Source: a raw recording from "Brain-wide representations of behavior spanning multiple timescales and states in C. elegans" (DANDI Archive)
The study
The authors record calcium in neurons across the head of freely crawling adult C. elegans while measuring locomotion and feeding with a separate camera. They ask how neurons represent behaviour, over which timescales, and how this depends on the animal's state.

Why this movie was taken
It is one recording of the collection, from an animal given one brief heat pulse halfway through about 16 min; it was not chosen for what it shows. Young adult, NeuroPAL strain SWF702; a stage tracks the head. Spots are neuronal nuclei, not identified here. Left: GCaMP as recorded (brighter with calcium). Top right: GCaMP centred and rotated to hold the head roughly still. Bottom right: calcium-insensitive red nuclear markers, aligned alike; changes shared with this panel are motion or focus. The clip is volumes 775-874 of 1615: 100 frames, about 0.6 s apart, 0 to 59.58 s. An infrared laser warms the worm by about 10 C for 1 s at about 16 s; the warming is gone within 3 s. Maximum depth projection, lightly smoothed, so nuclei at different depths overlap; fast movement smears nuclei. Contrast is fixed; no bleaching correction. Pixels 0.36 µm; the picture may be rotated or mirrored.

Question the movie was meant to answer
How does GCaMP brightness in the head neurons vary over this minute, in relation to the heat pulse and to the animal's movement?

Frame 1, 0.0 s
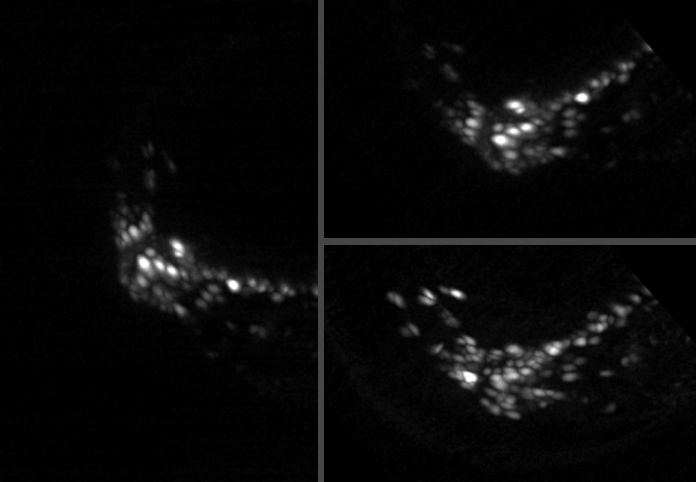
The brain of this crawling worm is a set of small ganglia packed around the pharynx and wired together through the nerve ring. Sensory neurons pass signals to interneurons, which bias command and motor neurons toward forward crawling, reversal or turning, while head motor neurons bend the neck. Voltage changes let calcium in, and GCaMP in the nuclei reports that calcium with some delay. The heat pulse, still about 16 s away, will test how this network shifts; in other work, an infrared pulse typically drives reversal, an omega turn and then forward crawling (PMC3520762).

The baseline is not a calm forward run: the tracking camera already scores a slow reversal, and pharyngeal pumping is sparse. The head is strongly bent. The sparse nuclei nearest the nose, probably pharyngeal neurons, lead back to an anterior cluster, then a narrow gap where the nerve ring likely passes, then the larger ganglia. A single-file row runs on along the inside of the bend, probably retrovesicular ganglion and ventral cord, which would make the bend ventral.

GCaMP is uneven: a few neurons behind the gap, a pair on the inner side and one in the row outshine their neighbours, whereas the nose-ward nuclei are dim despite strong red marker. One frame cannot separate high calcium from high expression; later changes relative to red will.

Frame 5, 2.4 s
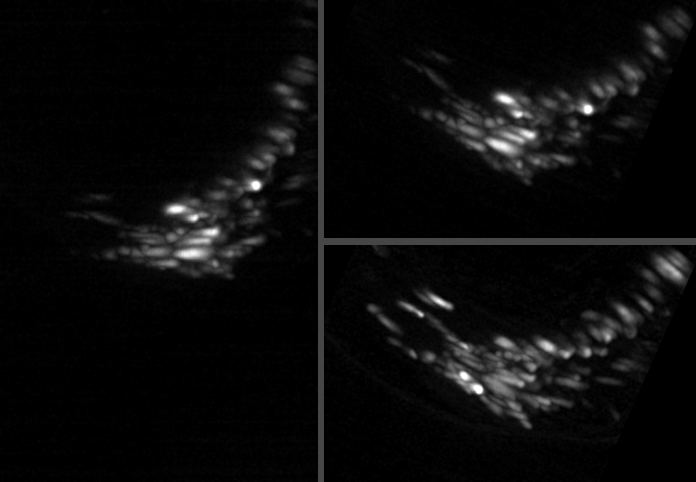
The worm is crawling slowly backward, at about 0.04 mm/s in the tracking record, so its neck is being drawn tail-first round a ventral curve. The neck axis turns steadily, through about 65 degrees in 2.4 s. The row of probable ventral-cord nuclei curves more strongly toward the inside of the bend at its rear, while the nose keeps almost the same ventral flexion. In a reversal, bends are passed headward, and A-type cord motor neurons driven by backward command interneurons probably power them; a curve deepening first behind the ganglia fits that, though a deeper ventral turn would look alike over so short a time.

Movement is fast enough in the last volume to smear GCaMP and red nuclei alike, so brightness there is unreliable.

Before that, the same neurons stay brightest: the trio behind the gap, the inner pair and the one in the row. None clearly follows the changing posture, although the brightest sit near the top of the display range, which would hide small changes. Their signal could reflect steady calcium during the reversal, strong expression or both. This is still unheated baseline.

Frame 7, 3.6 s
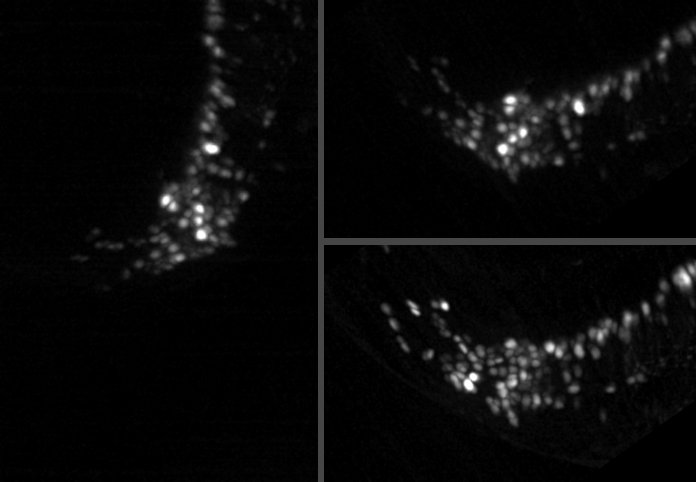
The reversing worm carries its neck smoothly on round the same curve: the axis turns a further 30 degrees or so, nose and probable ventral-cord row rotate together, and the ventral curvature hardly changes. The neck is therefore following the track of the trunk ahead of it in the direction of travel, rather than making a new head swing, with ventral muscle probably still held shorter than dorsal.

With the nuclei sharp again, the trio behind the gap, the inner pair and the row neuron are still brightest. Their persistence through the smeared volume suggests tonic calcium or strong expression rather than a response to that movement. The row neuron looks broader by the end, but its GCaMP is already at the top of the display range, so a calcium rise cannot be read from it, and a changing view or overlap with a neighbour is the simpler explanation. No network-wide change accompanies the turn, and heat has not been delivered.

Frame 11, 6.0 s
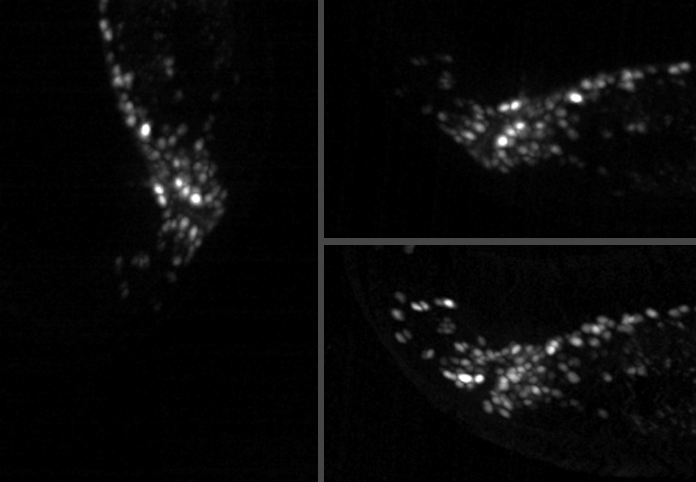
The reversing worm's neck is straightening from behind and starting to bend the other way while the nose stays flexed toward the original inside. The probable ventral-cord row still curves inward at first, is nearly straight about a second later, and finally bows slightly outward at its rear, giving a shallow S. Motor neurons are probably relaxing muscle on the original inner side and exciting the opposite side. The opposite curve appears behind the ganglia before the nose unbends, which is the order expected when bends travel headward in a reversal, the state the tracking camera records here; a roll about the body axis could exaggerate it.

The trio, the inner pair and the row neuron stay brightest without a clear step. The row neuron is compact again while still bright, so its earlier broadening was probably viewing angle or motion rather than rising calcium. Their steady brightness through a continuing reversal would suit neurons of the backward circuit, but with no other state yet seen it could equally be expression. This is still before the heat, so the posture change is spontaneous.

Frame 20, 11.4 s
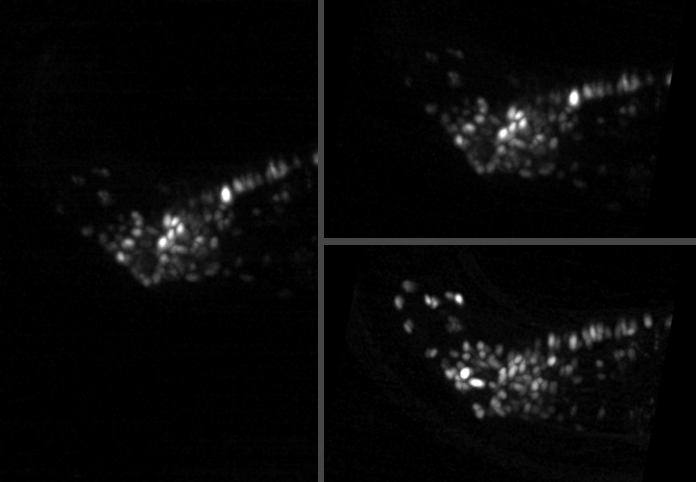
The worm, still reversing, swings its neck through a large reorientation before any heat arrives. For the first couple of seconds the opposite-side bend behind the ganglia deepens, as the probable ventral-cord row bows clearly outward while the nose stays flexed inward. From about 8.4 s the neck axis turns through nearly 90 degrees, and by the end the row is nearly straight. Body-wall muscle on alternating sides probably drives this. The outward bend vanishes before reaching the nose even though the animal is recorded crawling backward at 0.02 to 0.03 mm/s, so slow reversal here does not send every trunk bend through to the head, and neck posture alone is a poor guide to travel direction.

The row neuron stays the brightest throughout, again without tracking the bend. The inner pair dims near 11 s, but its red marker falls too as it ends up against the trio and the nerve-ring gap looks wider, so a head roll explains it best. A few nuclei on the nose side of the gap stand out slightly more in GCaMP at the end, but this view is new and the last volume is motion-smeared, so a calcium rise there is only tentative.

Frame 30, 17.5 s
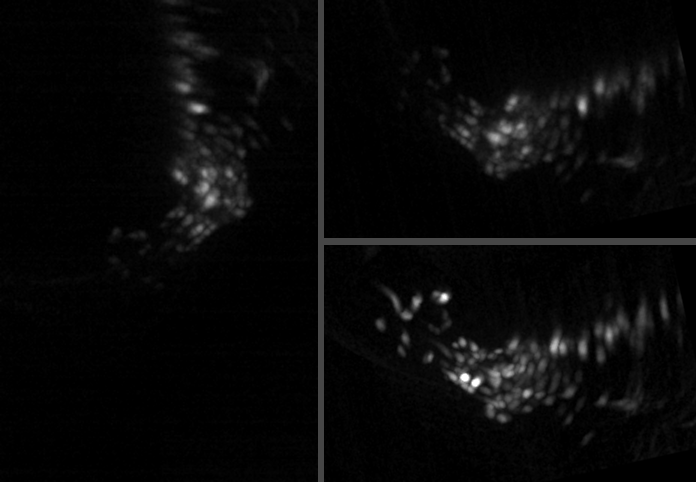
The heat pulse is followed almost at once by a vigorous reversal, probably a thermal escape response: the tracking camera scores its onset at 16.3 s. Before that the worm only drifts backward, near 0.03 mm/s, and its neck turns little. The nuclei smear at 16.9 s, and by 17.5 s the neck has swung through nearly 80 degrees while the nose stays flexed to the same side. Thermosensory neurons probably engage backward command neurons, as in other work where such pulses evoke reversal (PMC3520762). One pulse in an animal that was already reversing on and off cannot exclude coincidence.

The trio, inner pair and row neuron stay bright before the heat even after the first scored reversal ends. The pair's return to full brightness from about 13 s is matched by its red marker as the head rolls back, so it is not a calcium rise. At 16.9 to 17.5 s GCaMP falls across all nuclei together, by about a quarter relative to red. So uniform and abrupt a dip is the direct dimming of GCaMP by warmth, with smear added, rather than a brain-wide calcium fall, and it hides any fast heat response.

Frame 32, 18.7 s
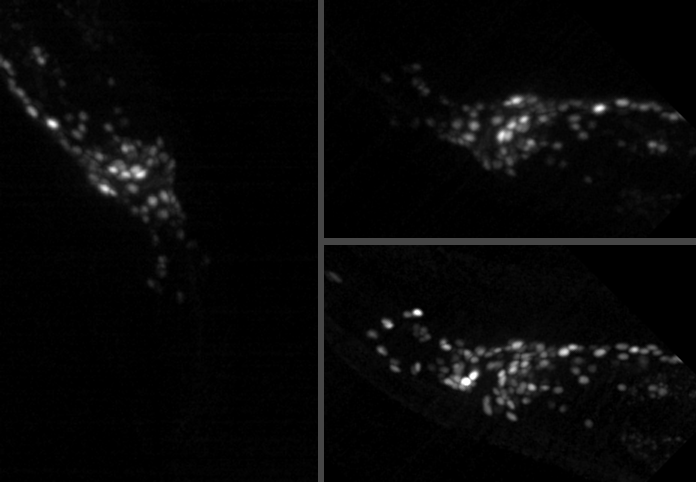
The worm's neck straightens as the violent swing winds down, within a reversal that the tracking camera records at close to 0.1 mm/s, much faster than before the heat. Muscle on the probable ventral side probably relaxes while the opposite side pulls. The neck has now turned about 135 degrees since the pulse. The sharp flexion toward the row side opens to a shallow curve, and the row ends as a thin file whose rear begins to bow dorsally while the nose is still ventral, again the trunk-first order of a reversal. Nuclei in both GCaMP and red change from streaks to compact spots, so the head itself has steadied.

As smear clears and the warming fades, GCaMP across the nuclei recovers to within about a tenth of its pre-heat level relative to red, and the inner pair, trio and row neuron stand out again. Their dimming at 17.5 s was therefore mostly temperature and motion rather than a calcium fall. A few nuclei on the nose side of the gap also stand out by 18.7 s, but sharper focus and head roll could do this. The probable pharyngeal nuclei stay dim, and no brain-wide calcium surge is evident.

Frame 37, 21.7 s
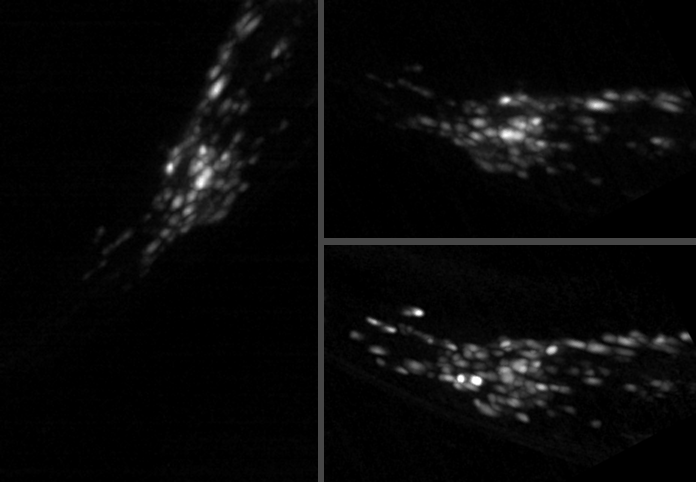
The worm keeps reversing fast, about 0.09 mm/s backward, and carries its neck back through some 70 degrees, now about 3 to 6 s after the heat pulse, so the escape outlasts the warming. By 21.7 s nuclei in both channels smear lengthwise, as expected when the head is pulled along the body axis.

The rear of the probable ventral-cord row curves to the dorsal side by 19.3 s and the nose straightens most at about 19.9 s, trunk slightly ahead of nose, which fits a headward reversal wave. By 21.1 s the row is straight and the nose flexes back toward the row side. The inner pair also closes on the trio and then separates again, so a transient head roll may exaggerate the bend.

The same bright neurons persist through this reversal, with the front trio neuron nearly back at its pre-heat brightness. One or two nuclei on the nose side of the gap stay prominent through 21.1 s, but one looks only slightly brighter than it did near 9 s, before the heat, so this is not convincing as a heat response. Probable pharyngeal nuclei remain dim, as suits an animal that is not pumping; the final smear makes brightness unreliable.

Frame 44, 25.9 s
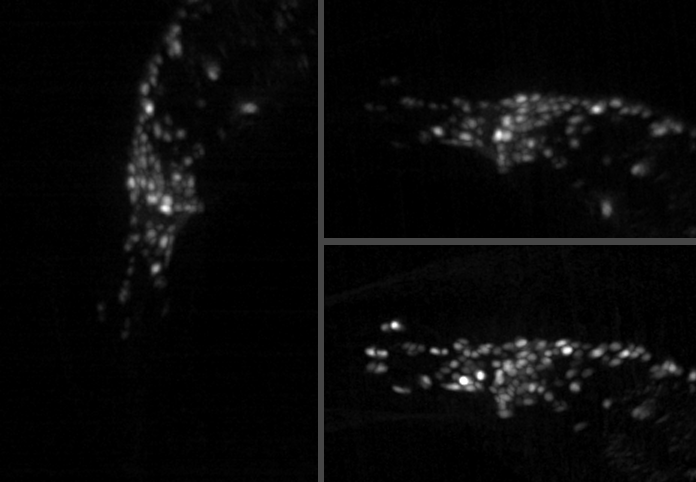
The worm ends its heat-time reversal and begins to crawl forward: the tracking camera scores the reversal's end at 22.9 s, about 7 s after the pulse. By 22.9 s the nuclei are compact and the probable ventral-cord row runs straight, tilting slightly toward its own side at the rear. By 24.1 s the rear has curved dorsally while the nose stays flexed toward the row side, and by 25.9 s the nose has straightened too. That trunk-before-nose order resembles a headward wave, yet it spans the switch in direction, so it is probably a bend left over from the reversal. The two brightest red nuclei merge and separate at a new angle, so the head also rolled. No deep ventral turn is visible at the switch.

The bright neurons begin to fade with the change of state. The inner pair loses over a third of its GCaMP while its red marker largely persists, and the row neuron dims although its red rises; the front trio neuron falls only slightly. Calcium is probably dropping in the first two as backward drive ends, with roll a partial contributor. A bright GCaMP structure with little red comes into view as the trunk bends, so its appearance is not activation.

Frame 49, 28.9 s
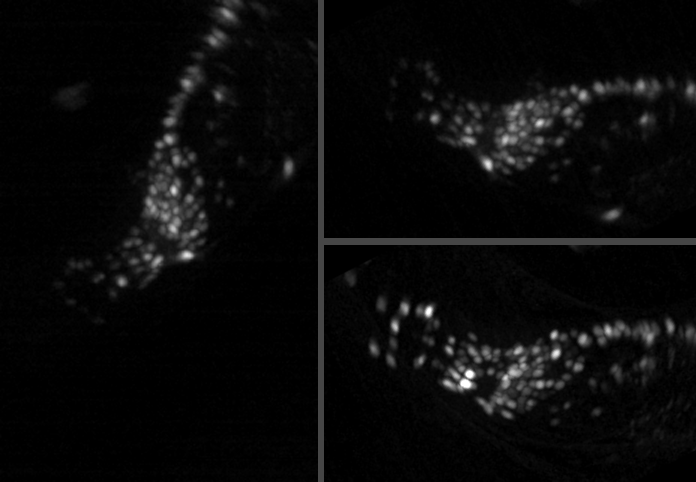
The worm crawls forward, at about 0.06 rising to 0.09 mm/s, and curls its nose toward the probable ventral side. The nose begins to flex by about 27.7 s, the neck joins it at 28.3 to 28.9 s, and the rear of the row unwinds its opposite curve to run straight. Head motor neurons are probably exciting ventral muscle and relaxing dorsal muscle. This bend starts at the nose and reaches the trunk after it, as forward crawling requires, unlike the trunk-first sequence before it.

One neuron at the edge of the ganglia just behind the nerve-ring gap, opposite the row, brightens progressively from 26.5 s and more than doubles to become the brightest GCaMP nucleus, without a matching red rise. Calcium probably increases there as forward crawling speeds up or the ventral bend develops, though the head may be rolling. The front trio and row neurons meanwhile each lose close to a third of their GCaMP, with smaller or no loss of red. High expression alone therefore cannot have made them bright: they were brightest while the worm backed and fade as it advances, which is how reversal-active neurons such as AVA behave in other work (PMC8439659). The probable pharyngeal nuclei remain dim.

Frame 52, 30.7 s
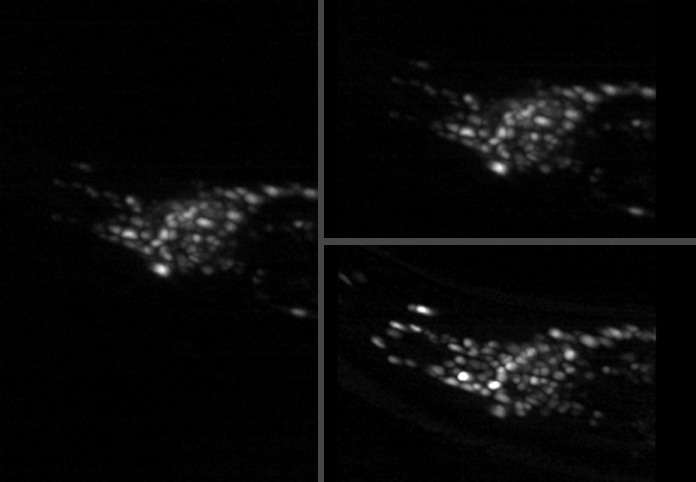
The forward-crawling worm swings its whole neck round by about 60 degrees while the ventral flexion near its nose changes little. The probable ventral-cord row, straight at 28.9 s, arches from 29.5 s so that its rear curves slightly toward the opposite, probably dorsal, side, giving a shallow S. Motor neurons are probably exciting dorsal muscle behind the ganglia while ventral muscle still holds the nose. Taken alone, a trunk curving while the nose stays put might suggest backing, but the tracking camera records forward movement, so this is one phase of a forward undulation. By 30.7 s nuclei lengthen along the body axis in GCaMP and red alike, as the head advances quickly.

The neuron at the dorsal edge behind the nerve-ring gap remains brightest through the swing, peaking near 30.1 s, while its red marker stays modest. That supports raised calcium sustained over several seconds of forward crawling, now about 14 s after the heat. The front trio neuron and the row neuron stay near their lowered level. A bright spot ahead of the gap at 30.1 s is probably overlapping nuclei, because the cluster shifts there in red too. No broad surge appears, and the probable pharyngeal nuclei remain dim.

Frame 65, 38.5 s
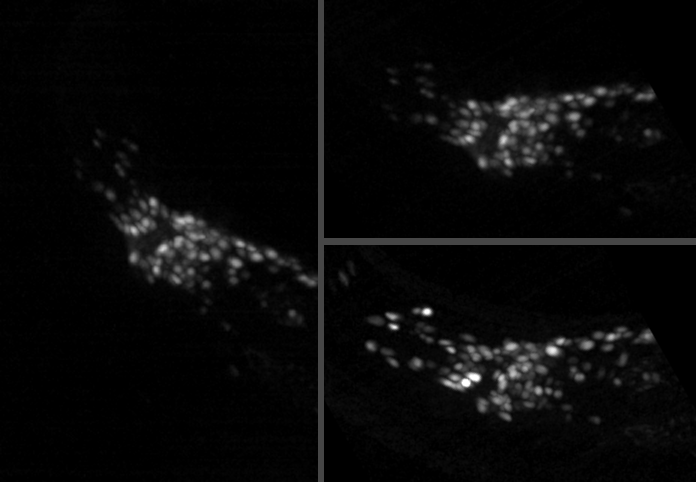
The worm ends its forward run, backs up briefly and sets off forward again on a new heading; the tracking camera scores a reversal from 34.3 to 36.7 s. The probable ventral-cord row is nearly straight to 34.9 s, tilts toward the nose-flexed side by 36.1 s to make an open ventral C, and is straight again by 38.5 s as the neck turns through about 70 degrees. The reversal-then-reorientation order resembles an escape sequence, but this bend, about 40 degrees across nose and neck, is shallower than the pre-heat bend of about 70, so an omega turn is not shown. A blurred object on the ventral side, present in GCaMP and red, is probably the worm's own body or tail; something similar was there at 15 and 29 s too.

The neuron at the dorsal edge behind the nerve-ring gap fades from about 31 s to half its peak by 34.9 s, while most of its red remains. Its calcium therefore probably falls before and into the reversal, ending a rise that belonged to the forward run. The front trio neuron brightens modestly at 35 to 36 s, as backing begins, with little change in red. No broad surge accompanies the turn, and probable pharyngeal nuclei remain dim.

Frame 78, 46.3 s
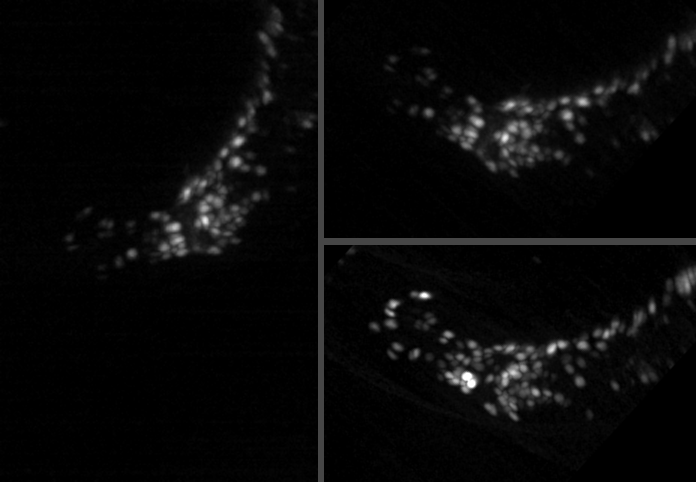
The worm first crawls slowly forward, then goes into another long reversal, which the tracking camera scores from 42.7 s. Through the forward part the probable ventral-cord row stays nearly straight with the nose mildly flexed toward it, and the neck turns only slowly. Once it backs up, at 0.06 to 0.07 mm/s, the neck swings the other way through nearly 100 degrees, and by 46.3 s the trunk behind the ganglia has curved ventrally too, making a C. Ventral body-wall muscle is probably contracting behind a nose that was already flexed; the rear of the row lies outside the view for part of this time, so the order of bending is not shown. A blurred object on the ventral side at 45.1 s, seen in GCaMP and red, may be the worm's own body.

The front trio neuron brightens from about 44.5 s, gaining roughly a third by 46.3 s with red unchanged, so its calcium probably rises within about 2 s of the reversal's start. Nuclei on the nose side of the gap are no brighter than a few seconds earlier. The dorsal-edge neuron stays modest during forward crawling and dims as the worm reverses, so its earlier rise does not recur. No late brain-wide response appears about 30 s after the heat.

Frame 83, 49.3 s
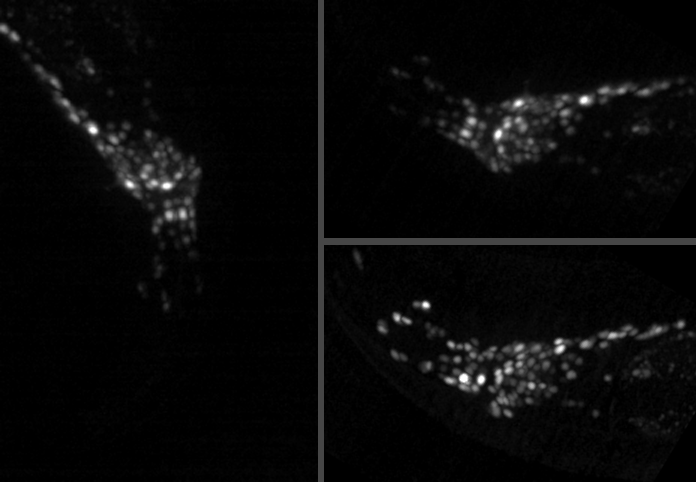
The reversing worm unwinds the ventral curve of its trunk while its nose stays flexed ventrally. The neck turns through nearly 80 degrees, and by 48.7 to 49.3 s the probable ventral-cord row runs almost straight. Ventral body-wall muscle is probably relaxing behind the ganglia as dorsal muscle takes over. The trunk straightens before the nose, which is the headward order expected while the tracking camera records backward crawling at about 0.06 mm/s.

Three sets of neurons brighten together as the reversal continues. The row neuron rises steadily from about 46.3 s, the front trio neuron keeps climbing, and a neuron on the ventral edge, probably one of the inner pair, joins them, so that by 49.3 s all are close to the brightness they had before the heat. Red rises only slightly by comparison, so calcium probably increases in all three; sharper focus and head roll, shown by the two brightest red nuclei separating, may add to it. In other work AVA calcium begins to rise at the onset of backing and peaks near its end (PMC8439659); these unidentified neurons follow a similar course and may belong to the same backward circuit. The response remains confined to a few neurons.

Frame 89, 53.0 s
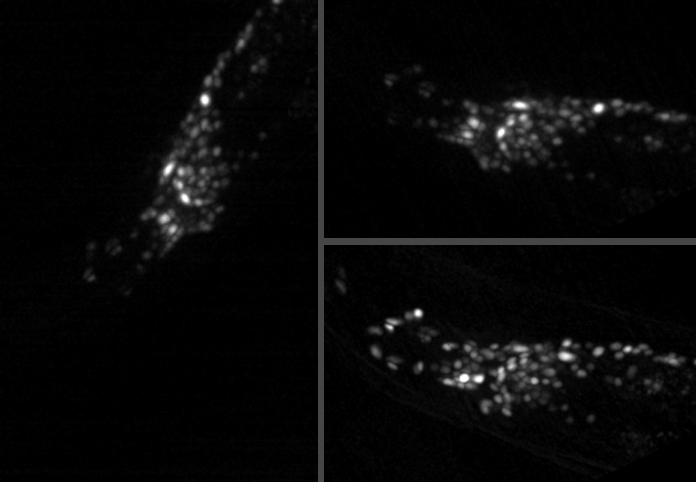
The worm, still reversing, swings its neck through about 60 degrees as a shallow dorsal bend passes through its front trunk. The rear of the probable ventral-cord row, straight at 49.3 s, curves dorsally from 49.9 s. The nose's ventral flexion shrinks most around 51.8 s, then returns by 53.0 s as the rear begins to straighten. Dorsal muscle behind the ganglia is probably contracting before ventral muscle near the nose briefly relaxes. This is the trunk-leading pattern of a reversal wave, although the dorsal bend never clearly reaches the nose. The lengthwise smear of both markers at 51.2 s fits the head being drawn back quickly along the body axis.

The row neuron, the front trio neuron and the ventral-edge neuron all stay bright through the swing, so their probable calcium rise outlasts the trunk's unbending and looks tied to the continuing reversal rather than to one bend phase. The ventral-edge neuron had reached this level by 49.9 s and does not rise further; because the brightest of these neurons are near the top of the display range, further increases could be hidden. Probable pharyngeal nuclei remain dim, in an animal that is not pumping.

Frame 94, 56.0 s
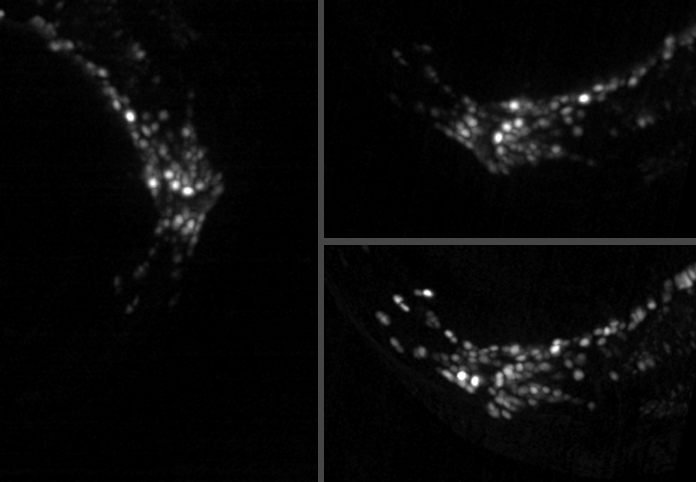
The reversing worm replaces its shallow dorsal trunk bend with a broad ventral one, folding neck and trunk into a C. The probable ventral-cord row straightens at 53.6 s, while both markers smear, then curves ventrally from 54.2 s and most strongly by 56.0 s. Ventral body-wall muscle is probably contracting while dorsal muscle relaxes. The curve strengthens at the rear as it also gathers near the ganglia and nose. With the tracking camera recording backward crawling at about 0.05 mm/s, a headward reversal wave is the likeliest reading, although the nose was already flexed ventrally and a ventral turn may be superimposed.

The row neuron and front trio neuron stay bright as the trunk changes from dorsal to ventral bending, supporting sustained calcium over bend-locked activity. Two neurons just behind the front trio neuron, probably the other trio members, become more prominent from 54.2 s. Their red marker increases as well, so the changing view accounts for at least part of this and a calcium rise is only tentative. The ventral-edge neuron remains bright without brightening further, and no brain-wide response appears.

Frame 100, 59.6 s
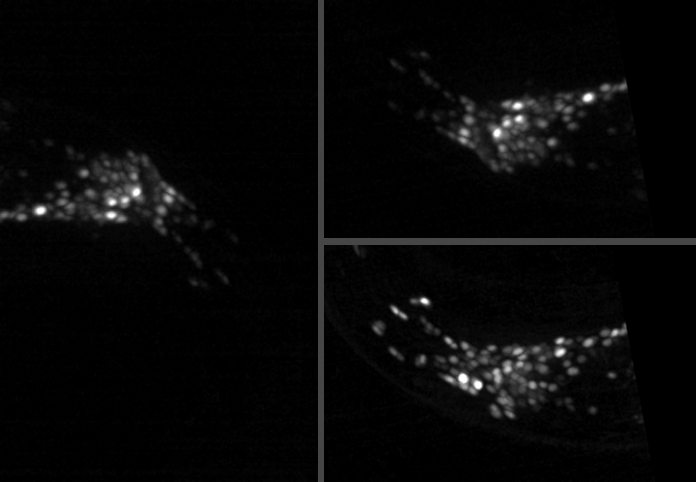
The worm unwinds the ventral C of its trunk as its long reversal slows, the tracking record averaging only about 0.02 mm/s backward over the last seconds. The probable ventral-cord row keeps its ventral arch to about 57.8 s and is nearly straight by 59.6 s, as the neck turns steadily, while the nose stays flexed ventrally. Ventral body-wall muscle behind the ganglia is probably relaxing as dorsal muscle takes over, and the trunk again changes before the nose, as a headward wave would.

The head also rolls transiently: the two brightest red nuclei merge and separate again. The ventral-edge neuron dims as it closes on the trio, with some loss of red, then recovers as they part, while nuclei on the nose side of the gap briefly stand out, so I read neither as a calcium change.

The row and front trio neurons stay bright through bend and roll, supporting calcium sustained for about 10 s of backing. The probable pharyngeal nuclei remain dim. Over this minute the clear GCaMP changes were confined to a few neurons, and they follow the animal's direction of travel: high in long reversals, low while it crawls forward, with one neuron the other way. None can be tied securely to the heat pulse itself.

